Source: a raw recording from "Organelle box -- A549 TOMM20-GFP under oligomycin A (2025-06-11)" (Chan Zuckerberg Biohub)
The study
Live A549 human lung adenocarcinoma cells, GFP-tagged at the endogenous TOMM20 (mitochondrial outer membrane), were given oligomycin A (0.5 or 5 µM), which blocks mitochondrial ATP synthase, or the vehicle DMSO. Filming began about 3 h or 21 h after treatment, with 9 fields per condition.

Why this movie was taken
It is one field of the uninfected DMSO control, well 04, treated 3 h before the first frame; it is a comparison for the oligomycin wells. It was not chosen for what it shows and may be uneventful. Top left: TOMM20-GFP. Top right: brightfield, one plane. Bottom left: nuclear stain. Bottom right: merge, GFP green and nuclei magenta. Spinning-disk confocal, 0.349 µm per pixel. Only 3 frames, at 3, 4 and 5 h after treatment, so cells can move, divide or detach unseen between them. GFP is a maximum projection that may not span the full cell depth. Fluorescence is reduced in size, at fixed contrast with gamma 0.7; the brightest parts can saturate. Bleaching, drift and focus are uncorrected. Fields of one well may overlap and are not independent replicates.

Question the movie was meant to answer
In cells given only vehicle, what do the mitochondria, nuclei and cell outlines look like from 3 to 5 h, and does anything change between frames?

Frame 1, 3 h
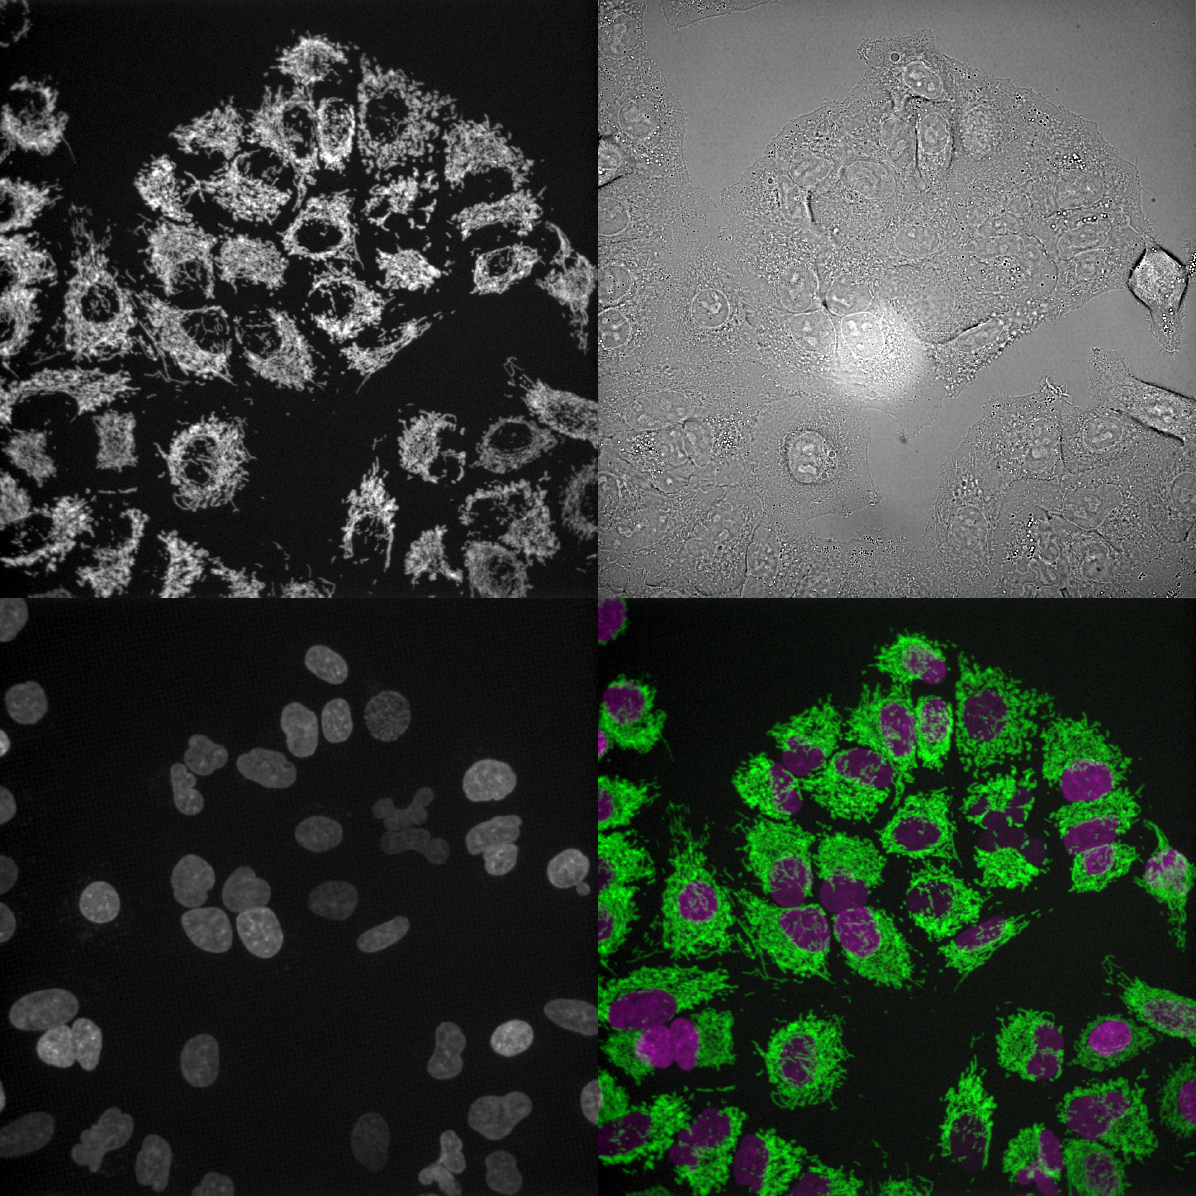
These A549 cells are spread as epithelial sheets, with a mitochondrial network serving each cell. TOMM20 is a receptor of the outer-membrane import complex, so its GFP tag outlines mitochondria but does not report membrane potential or ATP output. Normally, respiration pumps protons across the inner membrane and ATP synthase uses their return to make ATP, while fission, fusion and microtubule transport set network shape. Oligomycin blocks that return; in other cells this raises membrane potential, slows respiration, shifts ATP supply to glycolysis and can fragment mitochondria. This vehicle well shows the behaviour against which such effects are judged.

At 3 h the cells look well attached: mitochondria form dense perinuclear meshworks of tubules, with thinner strands reaching into flat cytoplasm, and an island borders open substrate with thin lamellae. One narrow, refractile cell at the island's right flank is less spread, perhaps retracting or migrating. Several nuclei are lobed or indented, so irregular nuclei are already present without drug; their cause is unknown.

Near the island's top, one nucleus has coarsely speckled chromatin and its cell holds shorter, dispersed mitochondria. That would fit early prophase, when mitochondria commonly divide, but one frame cannot establish it.

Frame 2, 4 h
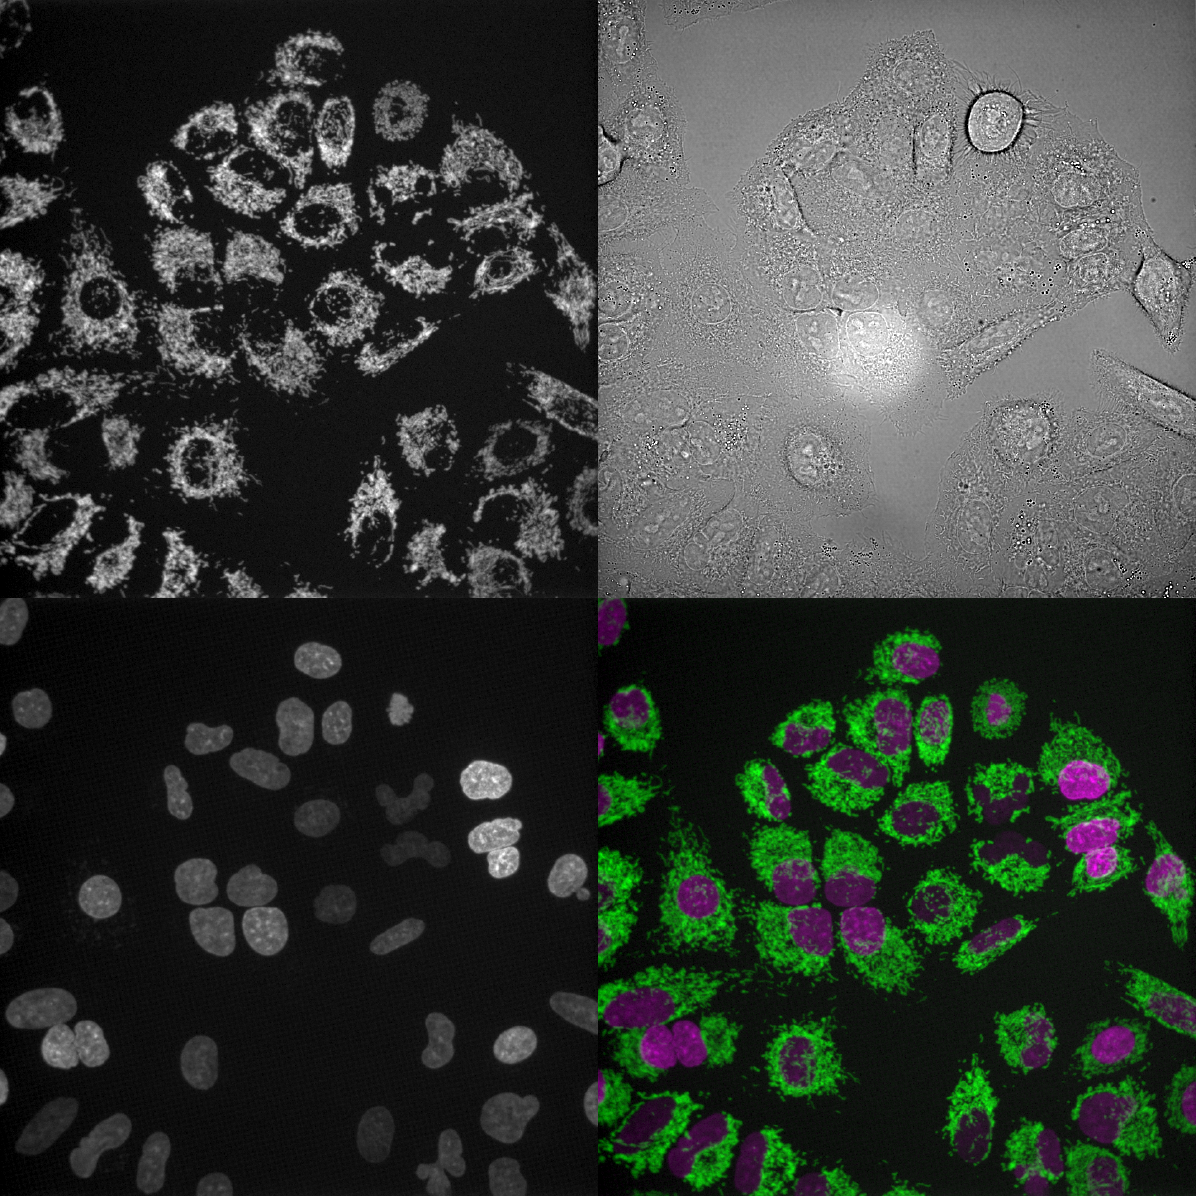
The suspected prophase cell near the island's top has entered mitosis, which supports the earlier reading. Its speckled nucleus is now a small, irregular chromatin mass without a clear plate, probably prometaphase; it covers about a third of its former area with unchanged total stain, as expected when the same DNA is packed more tightly. The cell has rounded up, as cortical actomyosin and osmotic pressure normally drive, while retraction fibres still tether it to the substrate. Its TOMM20-labelled mitochondria are short pieces packed around the chromosomes; in other cells, CDK1-driven Drp1 activity divides mitochondria so that both daughters inherit some.

Many interphase cells have also changed: long tubules, including those crossing over nuclei, have given way to shorter rods and dots. This suggests a shift toward fission without oligomycin, possibly from imaging light or medium stress. Right-flank cells in the same frame keep long tubules, so cells differ, and a general loss of focus is unlikely. Shortening alone therefore cannot be credited to the drug.

Three right-flank nuclei have about doubled their total stain while shrinking by a tenth or less. Compaction alone cannot explain that; more dye has probably entered or less is being pumped out, and their cells remain spread. By contrast, a lower-right cell with a bilobed nucleus has drawn in its lamella onto short fibres while its nucleus stays dim, so retraction has begun in a cell that is not dividing. The narrow refractile neighbour has changed shape but stays attached.

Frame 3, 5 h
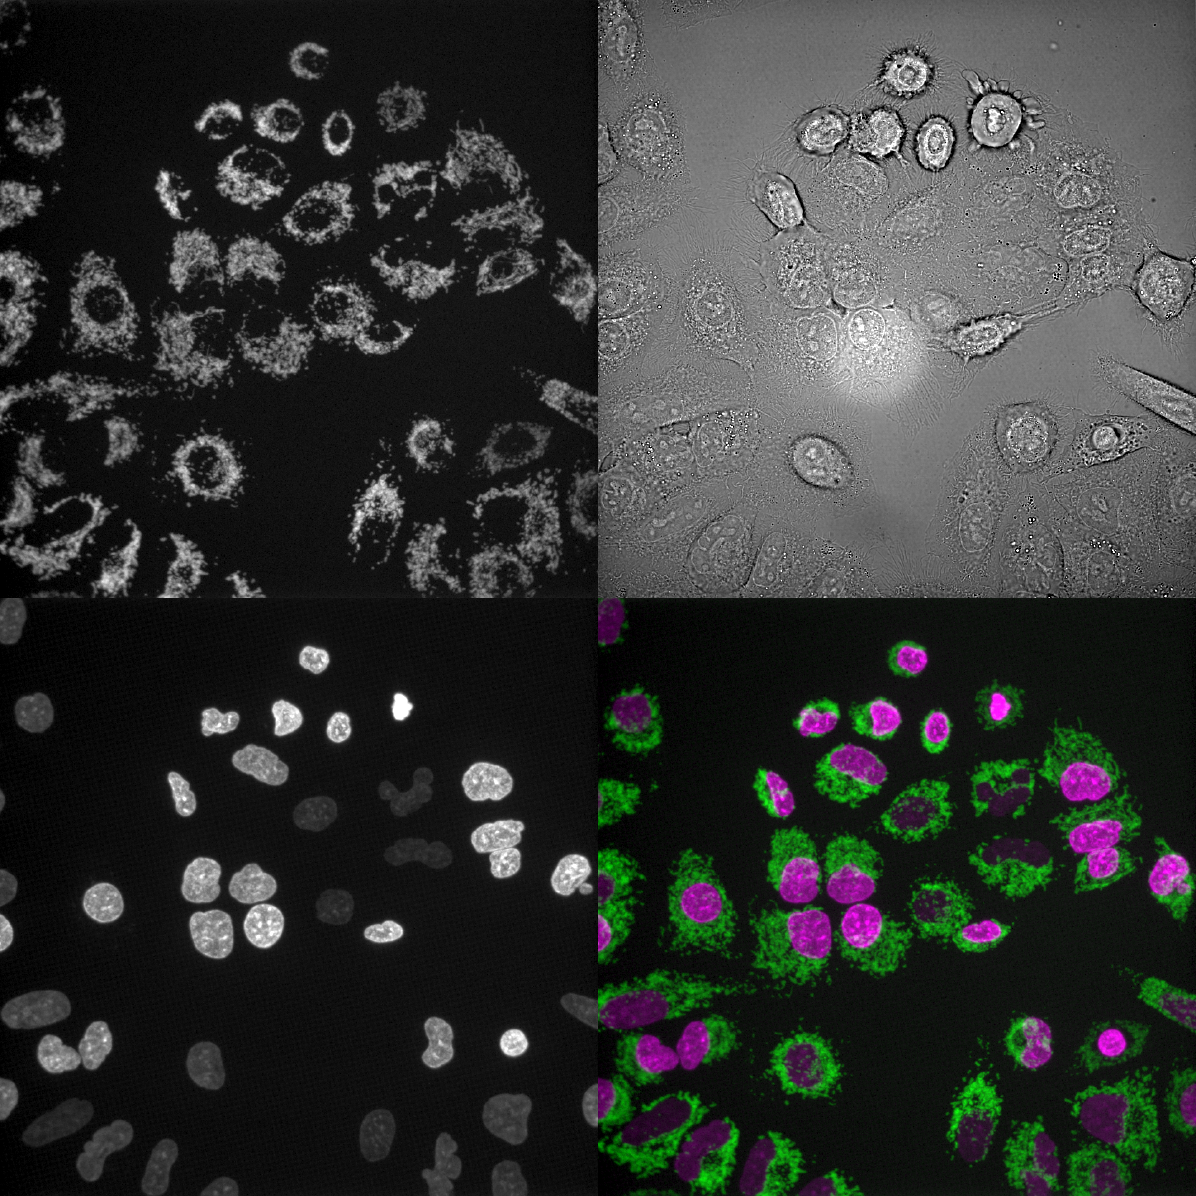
Contraction without oligomycin is now widespread, and most affected cells look stressed rather than mitotic. Along the island's top and left edges, and in the spindle-shaped cell on its lower edge, cells have rounded or narrowed, with mitochondria drawn in around nuclei that are still single and unsegregated. Several of these nuclei have shrunk to between half and three-fifths of their area. Cells that remain flatter, including the central cluster and its left neighbours, have also pulled back lamellae, leaving retraction fibres across formerly covered substrate. Actomyosin contraction with weakening adhesion probably drives this.

Total nuclear stain has roughly doubled or tripled both in most contracted edge cells and in the flatter central four, whose nuclei shrank much less. Extra dye uptake or lost efflux therefore probably adds to compaction. In the lower-right cell that retracted first, the nucleus brightens only now, so dye gain did not have to precede contraction.

The mitotic cell has not divided. Its chromatin is one dense mass and its surface bears bulbous protrusions, so it is probably delayed or dying, although a metaphase plate cannot be excluded. Another lower-right cell has vacuolated cytoplasm and a round nucleus of half its former area; its total stain rises only modestly, so compaction explains much of its brightness, consistent with early death.

Mitochondria are shorter still in most cells, supporting real fragmentation, yet the bright right-flank cells keep long tubules, so dye gain alone does not predict fragmentation. Light damage sensitised by the DNA dye is a plausible common cause, but DMSO or medium stress remains possible. This control is therefore not a healthy baseline at 5 h.

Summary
TOMM20-GFP marks the outer membrane of a mitochondrial network whose shape depends on fission, fusion and transport; it does not report ATP output. At 3 h, attached A549 cells hold dense perinuclear tubules with thin strands reaching into flat cytoplasm, and one cell near the island's top appears to be in prophase. By 4 h that cell has rounded up with condensed chromosomes, a non-dividing lower-right cell has begun to retract, and many interphase networks have shortened into rods and dots, probably through a shift toward fission. Three right-flank nuclei double their total stain, yet their cells stay spread and keep long tubules.

By 5 h, cells along the island's top, left and lower edges have contracted, drawing mitochondria around smaller, brighter, unsegregated nuclei, and many flatter cells have pulled back lamellae, leaving retraction fibres. The mitotic cell has not visibly divided and its surface bears protrusions, and a lower-right cell has a shrunken nucleus. Spreading stress, with actomyosin contraction and loss of adhesion, probably links these changes. Phototoxicity sensitised by the dye is plausible and strong light can prolong mitosis in human cells (PMC10620154), but the cause is not shown.

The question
The movie answers the question partly. In vehicle, mitochondria are mostly tubular at 3 h, shorter at 4 h and largely short or punctate at 5 h, except in the right-flank cells. Separate mitochondrial pieces average about 3.4, 3.0 and 2.7 µm; this is a rough measure, but fading or mild blur does not reproduce the fall. Total TOMM20 signal falls by about 45%, which bleaching alone could cause. Interphase nuclei stay oval or lobed; three brighten strongly at 4 h and about half have clearly brightened by 5 h, with shrinkage in many contracted cells. Outlines are mostly flat at 3 h, one mitotic cell has rounded and another has begun retracting by 4 h, and contraction is widespread by 5 h.

Three other fields of this well show the same shortening, brightening and contraction. A DMSO field first filmed at 21 h shows milder brightening over its own three frames, so brightening is not confined to 3 to 5 h after DMSO. In the oligomycin 5 µM field first filmed at 3 h, mitochondria are already shorter at the first frame, and its cells also contract and bleb by 5 h. Late contraction therefore cannot by itself be credited to the drug. Without an unimaged or untreated well, light, dye, DMSO and medium effects cannot be separated, and hourly sampling hides much of the order of events.

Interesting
1. Nuclear staining rises in some cells but not their neighbours: a lobed pair and two rounder nuclei in the island stay dim through 5 h. Cells may differ in dye efflux or membrane permeability. In the other fields of this well, nuclei in regions covered by two opened fields about doubled their total stain, against about 1.1-fold in regions covered by one. This suggests an effect of light dose, but position is a confounder and not every field was examined. Test with deliberate single and double exposure, an efflux inhibitor and a dye-free nuclear marker.

2. Contraction mostly accompanies bright nuclei, but the link is loose: a cell below the island rounds partly with a dim nucleus, a lower-right cell retracts before its nucleus brightens, and right-flank cells brighten first yet stay spread with tubular mitochondria. Dye gain and contraction may be parallel results of one stress. Moderate confidence in the mismatch, low in cause. Vary dye and light dose separately, and add a ROCK inhibitor to test contractility.

3. The vacuolated lower-right cell's nucleus shrinks to half its area with only about 1.3 times its earlier stain while its cytoplasm stays fairly spread, and its TOMM20 signal was already comparatively faint at 3 h. It may be dying by a different route from the edge cells. Low confidence, from one cell. Faster imaging with caspase and membrane-integrity reporters would test this.

